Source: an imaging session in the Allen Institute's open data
# A visual cortex that surges when a grating is left out

Large drifting gratings are the usual way to excite visual cortex. In this mouse, nearly half of the neurons in primary visual cortex (V1) were more active when a grating was left out than when it was shown. Only a quarter were excited by any direction of drift. Much of the local network paused after each grating appeared and paused again after it vanished. When the mouse ran, the first pause disappeared.

A second surprise came from repetition. Neurons tuned to a grating that was shown more than two thousand times responded weakly while the repeats lasted. Afterwards, in the resting mouse, they responded more strongly than in the same test beforehand.

## The circuit and the experiment

V1 receives the image from the thalamus and passes it to the neighbouring lateromedial area (LM), among others. In both areas, excitatory neurons tuned to the orientation of edges are embedded in dense local inhibition. The experiment, part of the Allen Institute's OpenScope programme, asks how these circuits treat events that break a pattern.

The mouse was a 106-day-old male, head-fixed on a disc and watching passively. Its neurons, excitatory and inhibitory alike, carried the fast calcium indicator jGCaMP8s, concentrated in their cell bodies. A two-photon microscope followed 1,014 neurons in V1 and 986 in LM for 73 minutes, at 9.5 frames per second. Each area was sampled at four depths, near 70, 190, 300 and 400 µm. Activity is given as the percentage change in fluorescence (ΔF/F).

Full-screen gratings appeared for 0.37 s, once every 0.70 s. A six-minute mixed block showed 14 directions of drift in random order, with occasional blanks and stationary gratings. A 27-minute oddball block then showed one standard grating 2,134 times. It was interrupted 35 times each by a 45° rotation, a 90° rotation, a stationary grating and an omission. The mixed block was then repeated exactly. Later blocks included gratings without gaps, the standard at irregular intervals, a film of moving zebra-like stripes, and small patches that mapped receptive fields.

Stimulus-specific activity began within about one imaging frame of the recorded onsets, so stimulus and imaging times agree. The mouse ran for only 13% of the session. Most of what follows therefore describes a cortex at rest.

## 1. Many V1 neurons prefer a brief blank to a grating

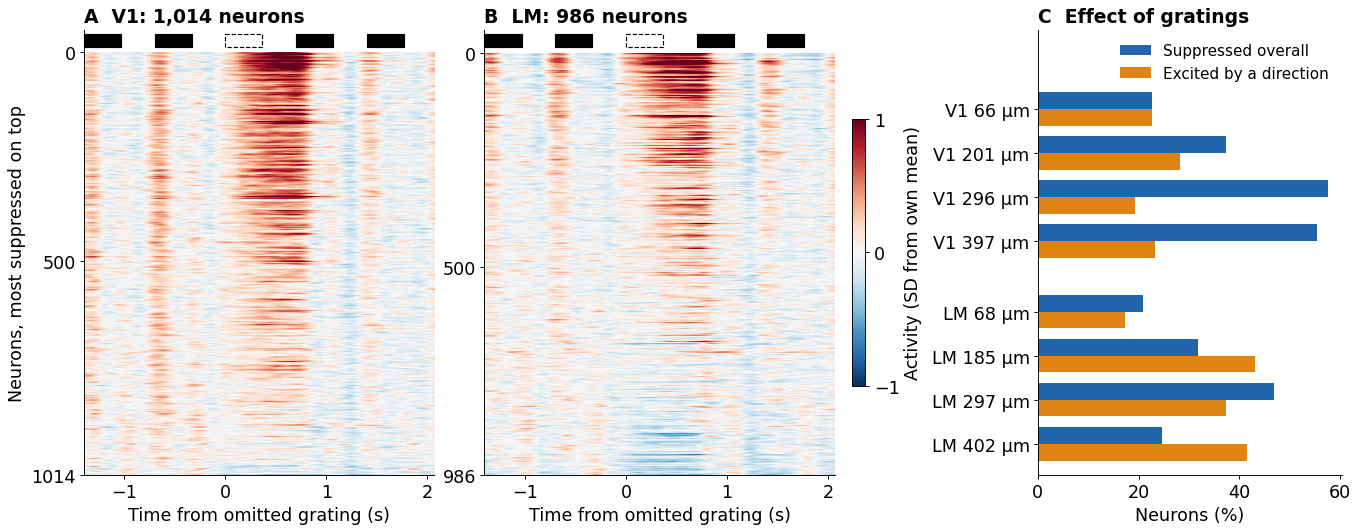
Panels A and B show every neuron around an omission in the oddball block, with black bars marking the gratings. The neurons are ordered by their behaviour in the separate mixed blocks. The largest event is the missing stimulus.

In the mixed blocks, 46% of V1 neurons were reliably less active during and just after gratings than during blanks, where chance would give about 1%. I call these neurons suppressed. Counting only the grating itself, the share was 34%. Only 24% were excited by even one of the 14 directions. Mean V1 activity was 2.7% ΔF/F with gratings and 6.4% with blanks, and firing inferred from the calcium signal was 60% lower. Suppression was commonest in the two deeper planes, where it reached 55–58% of neurons, against 23% near the surface (panel C).

LM was more evenly divided, with 31% suppressed and 36% excited, and its inferred firing fell by only 18%. Its deepest plane was the only one in which gratings raised mean activity.

The surrounding mesh of axons and dendrites also dimmed, but that cannot explain the whole effect. With its signal subtracted in full, 35% of V1 neurons and 27% of LM neurons were still suppressed. Nor does the result depend on the blank being a surprise. After ordinary one-second or longer gaps in the irregular block, the next grating suppressed about half of V1 neurons.

A brief blank is not rest, however. The session had no long grey period, and its nearest substitute was a screen empty but for small patches far from the receptive fields. In the still mouse, the suppressed V1 neurons then averaged about 3%, much nearer their 2% with gratings than their 10% in blanks. Much of the difference may therefore be a rebound above rest.

The suppressed neurons were not blind. In V1, 88% of them responded repeatably to the two showings of the film. A 20° patch of grating near the local receptive fields excited 37% of them and inhibited only 6%, although the excited share fell to 17% when the mouse was not running. LM at 300 µm was different. There, a third of the suppressed neurons were inhibited by the small patch too.

Other work has shown that most mouse V1 neurons respond less to large stimuli than to small ones (Ayaz and colleagues, 2013, Current Biology). My guess is that this surround suppression holds down all but the best-matched cells, and that the others overshoot when it is lifted. The patches also had finer, faster stripes, so size is not proven to be the cause.

## 2. The network pauses twice for every grating

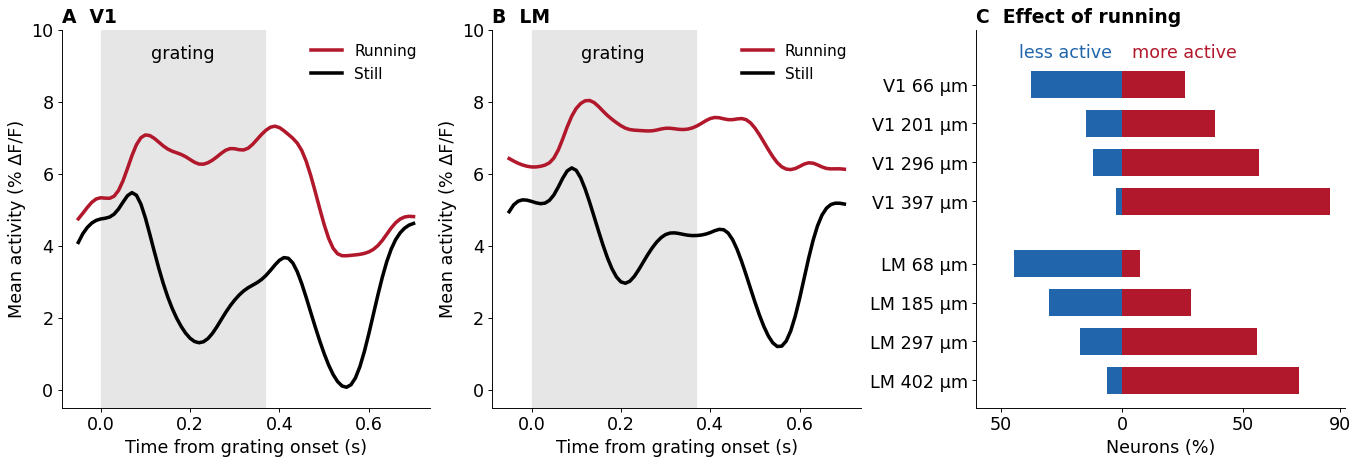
The suppression had a precise shape in time (black curves in panels A and B). In the still mouse, mean V1 activity rose briefly to 5.5% at 70 ms after a grating appeared, then fell to 1.3% at 220 ms. It recovered to 3.7% and fell again, to 0.1%, about 180 ms after the grating disappeared. LM paused at almost the same moments, 210 ms after onset and 180 ms after offset.

The second pause took fluorescence lower, and it was widely shared. It involved 72% of all neurons, or 42% with the surrounding signal fully subtracted. Mean V1 activity dropped at that moment on 84% of single presentations.

The pauses kept their timing when gratings came at irregular intervals, so they are not an echo of the stimulus rhythm. A pause also came about 0.2 s after the shorter gratings of the gapless block gave way to a blank. Stray light from the screen is an unlikely cause, since it would follow the stimulus without delay.

An abrupt change in the image thus seems to interrupt the resting network about a fifth of a second later, whether contrast is added or removed. Voltage imaging in other mice has shown that visual stimuli can trigger bouts of a 5 Hz rhythm, in which the V1 pyramidal population is depolarised and then hyperpolarised together (White and colleagues, 2026, Communications Biology). My guess is that each pause is the silent phase of such a cycle. The imaging here was too slow to establish a rhythm at that frequency.

## 3. Running removes the first pause and favours deep neurons

When the mouse ran, the first pause all but vanished (red curves). V1 stayed above 6% at the moment when it would otherwise have dropped to 1.3%. The second pause remained in V1, from a higher starting level, and was faint in LM.

Running did not simply add activity. In the mixed blocks, V1 activity during blanks was about the same at rest and in motion, 6.6% and 6.3%, although only 20 blanks fell during running. Activity with gratings rose from 2.1% to 5.5%. In LM, gratings changed from lowering mean activity to raising it. A moderately dilated pupil without running was not enough: V1 then averaged 7.1% during blanks and 2.6% with gratings.

These averages hide two opposing groups. V1 neurons that were suppressed at rest kept about half of their suppression during running, with 10.3% in blanks and 5.7% with gratings. The other neurons were now excited on average, which nearly cancelled the difference. Suppressed LM neurons kept about 70% of theirs.

During the flashed gratings, the effect of running changed with depth in both areas (panel C). Near 70 µm it lowered activity in 43% of neurons and raised it in 13%, an imbalance that came mostly from LM. Near 400 µm it raised activity in 79% and lowered it in 5%, or 51% and 17% with the surrounding signal fully subtracted. The intermediate planes fell in order between them.

Movement of the brain could imitate such a gradient, but the effect depended on what the mouse saw. During the film, running raised mean activity in every plane, including the superficial LM plane that it had quietened during gratings.

Locomotion is known to weaken surround suppression (Ayaz and colleagues, 2013), which fits the change seen here. Its effects on interneurons also depend on cell type, depth and stimulus (Dipoppa and colleagues, 2018, Neuron). A plausible reading is that running takes the deeper layers out of their pause-prone resting state, while large gratings recruit extra inhibition near the surface. The recording cannot say which of its neurons were inhibitory.

## 4. Most of the omission response also appears in ordinary gaps

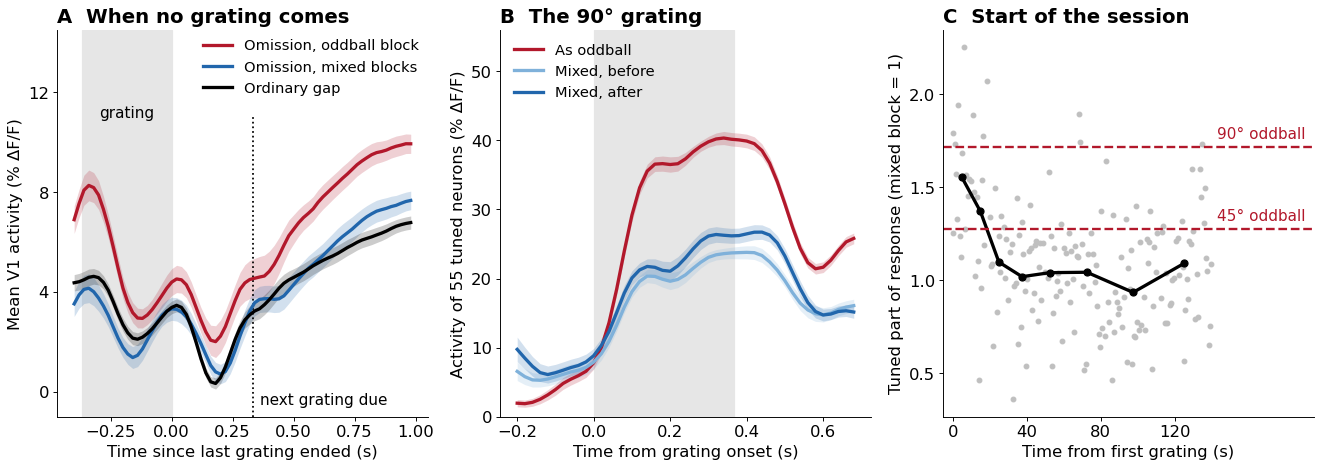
Omitting the standard raised activity in 60% of V1 neurons and 38% of LM neurons, relative to showing it. On its own, this would look like a massive signal that a prediction had failed.

But the rise began before the missing grating was due, as the network climbed out of its second pause (panel A). A similar rise filled the ordinary gaps of the irregular block, where no particular moment was promised. It levelled off within a second and held for two seconds in the longest gaps. Largely the same neurons took part: their responses to omissions and to ordinary gaps correlated at 0.80.

Context may add something. Between 0.5 and 1 s after the last grating, V1 in the still mouse reached 8.8% in the oddball block. It reached 6.7–7.0% in the mixed blocks and 5.8% in ordinary gaps. For unknown reasons, V1 was already more active before the oddball omissions, but their excess over the mixed blocks survived allowing for this and for pupil size. It did not grow over the 27 minutes.

Electrical recordings in mice performing a task likewise found that visual cortical firing ramps through an omission, with no distinct response at the expected time (Nitzan and Buzsáki, 2025, Science Advances). Here, most of the response is probably the release and rebound that follow any grating. The remainder could reflect expectation, or a stronger rebound after a long run of identical stimuli.

## 5. Rotated oddballs are amplified, but surprise is not proven

Neurons tuned to the rotated gratings, identified in a separate block, responded more when those gratings were oddballs than when they appeared in the mixed blocks. In the still mouse, the gain was 1.4-fold for the 45° grating (59 neurons) and 1.6-fold for the 90° grating (55 neurons, panel B). Both areas showed it, and it held against both the earlier and the later mixed block.

This is the standard result, usually called deviance detection (reviewed by Ross and Hamm, 2020, Frontiers in Neural Circuits). Two observations limit that reading here. First, the stationary grating broke the pattern just as rarely, yet the neurons tuned to it gained almost nothing (1.05-fold). It shared its orientation with the standard, so adaptation could have masked a gain.

Second, responses faded in the mixed block itself. In the first ten seconds of the session, tuned neurons were twice as active as later in that block, although most other neurons were also brighter as imaging began. The tuned part of the response, measured against neurons preferring the perpendicular orientation, started about 1.5 times higher (panel C). The advantage was gone within 40 seconds, while the mouse sat still and its pupil hardly changed. On the same measure, the oddballs gained 1.3-fold and 1.7-fold.

Recovery from adaptation could therefore supply much of the gain. In the mixed block, a neuron meets something near its preferred orientation every few seconds. In the oddball block it typically rests for tens of seconds. Such adaptation would have to build up slowly, since oddballs recurring within 15 seconds evoked as much as those after longer waits. A true surprise signal remains possible, particularly as the first gratings of a session may be surprising too.

## 6. At rest, the repeated orientation comes back stronger

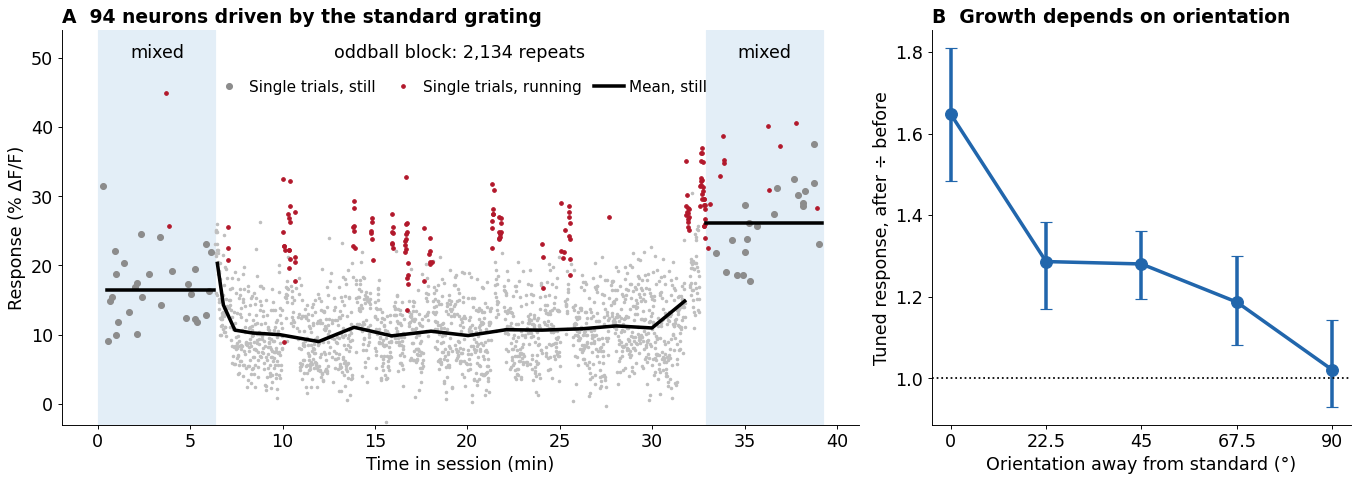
The 94 neurons driven by the standard adapted as expected (panel A). Their response fell from 23% over the first few repeats to about 11% within a minute and a half. In the still mouse it stayed there until the last minute or so, when it climbed as the mouse grew restless. This weakening was not a hard limit. When the mouse ran, the same neurons answered the same grating with about 26%.

When the mixed block returned, their response at rest was 26%, compared with 16% in the identical block half an hour earlier. The increase depended on orientation (panel B). Across neurons chosen even-handedly from both blocks and measured on other trials, leaving out the session's first 30 seconds, tuned responses at the standard's orientation grew 1.65-fold (95% interval 1.48–1.81). They grew about 1.3-fold at 22.5° and 45° away, 1.2-fold at 67.5°, and not detectably at right angles (1.02-fold).

Among neurons preferring the standard's orientation, 84% increased their response. Both areas showed the growth. It was about as large for the opposite direction of drift, which never appeared in the oddball block. What changed was therefore tied to the orientation of the stripes.

The mouse was somewhat more alert in the second block, but the increase survived matching for pupil size or eye position. A drift of focus should have affected all orientations alike. The growth did depend on state, however. In the few running trials, responses grew only about 1.1-fold, both near the standard's orientation and far from it. Nor did the later responses exceed those to the session's very first gratings.

Repeated exposure to a grating is known to enlarge the electrical response it evokes in V1. That plasticity, however, takes hours to emerge and depends on sleep, and calcium responses of layer 4 cell bodies actually shrink (Kim and colleagues, 2020, Frontiers in Cellular Neuroscience). The change here was faster and had the opposite sign in cell bodies.

My guess is that repetition loosened the adaptation or inhibition that restrains these neurons at rest, without raising the most they can give. Only one orientation served as the standard, so a slow change of state that happens to favour that orientation cannot be excluded.

## 7. Beneath these swings lies a sparse and stable code

Response sizes changed twofold with history and behaviour, but preferences barely moved. Of 349 neurons clearly excited and tuned in the first mixed block, 94% preferred the same orientation, to within 22.5°, about half an hour later. Chance would give 39%. Their tuning curves correlated at a median of 0.92, and preferences agreed almost as well across the half hour as between alternate trials of one block. Suppression was equally persistent: 98% of neurons suppressed in the first block were again less active with gratings in the second.

Any one direction excited only 7% of V1 neurons and 13% of LM neurons, while it suppressed about 40% and 26%. That was ample to identify the stimulus. A linear readout trained on the first block named the direction of single gratings in the second, out of 14, with 94% accuracy from V1 and over 99% from LM. Even the suppressed V1 neurons alone gave 65%, so their remaining activity is itself tuned.

Large calcium events, those exceeding five times the noise, were rare and brief. The median neuron produced 1.5 per minute, with a peak near 70% ΔF/F and a width of about 0.23 s, or two imaging frames, at half height. The busiest tenth of neurons produced 38% of them. Such events are probably bursts, and most isolated spikes will have gone uncounted.

The likely arrangement is that fixed excitatory connections set what each neuron prefers, while inhibition, adaptation and behavioural state set how strongly it responds.

## What this session adds

In this resting mouse, a large grating produced strong activity in a few well-tuned neurons, while many of the rest were more active in the brief blanks. Leaving a grating out could therefore look like a powerful response, even when no prediction had failed. This is one animal, with one small field in each area, so the contrast between V1 and LM may not generalise. The growth at the repeated orientation is the result that most needs a second test, with a different grating as the standard.

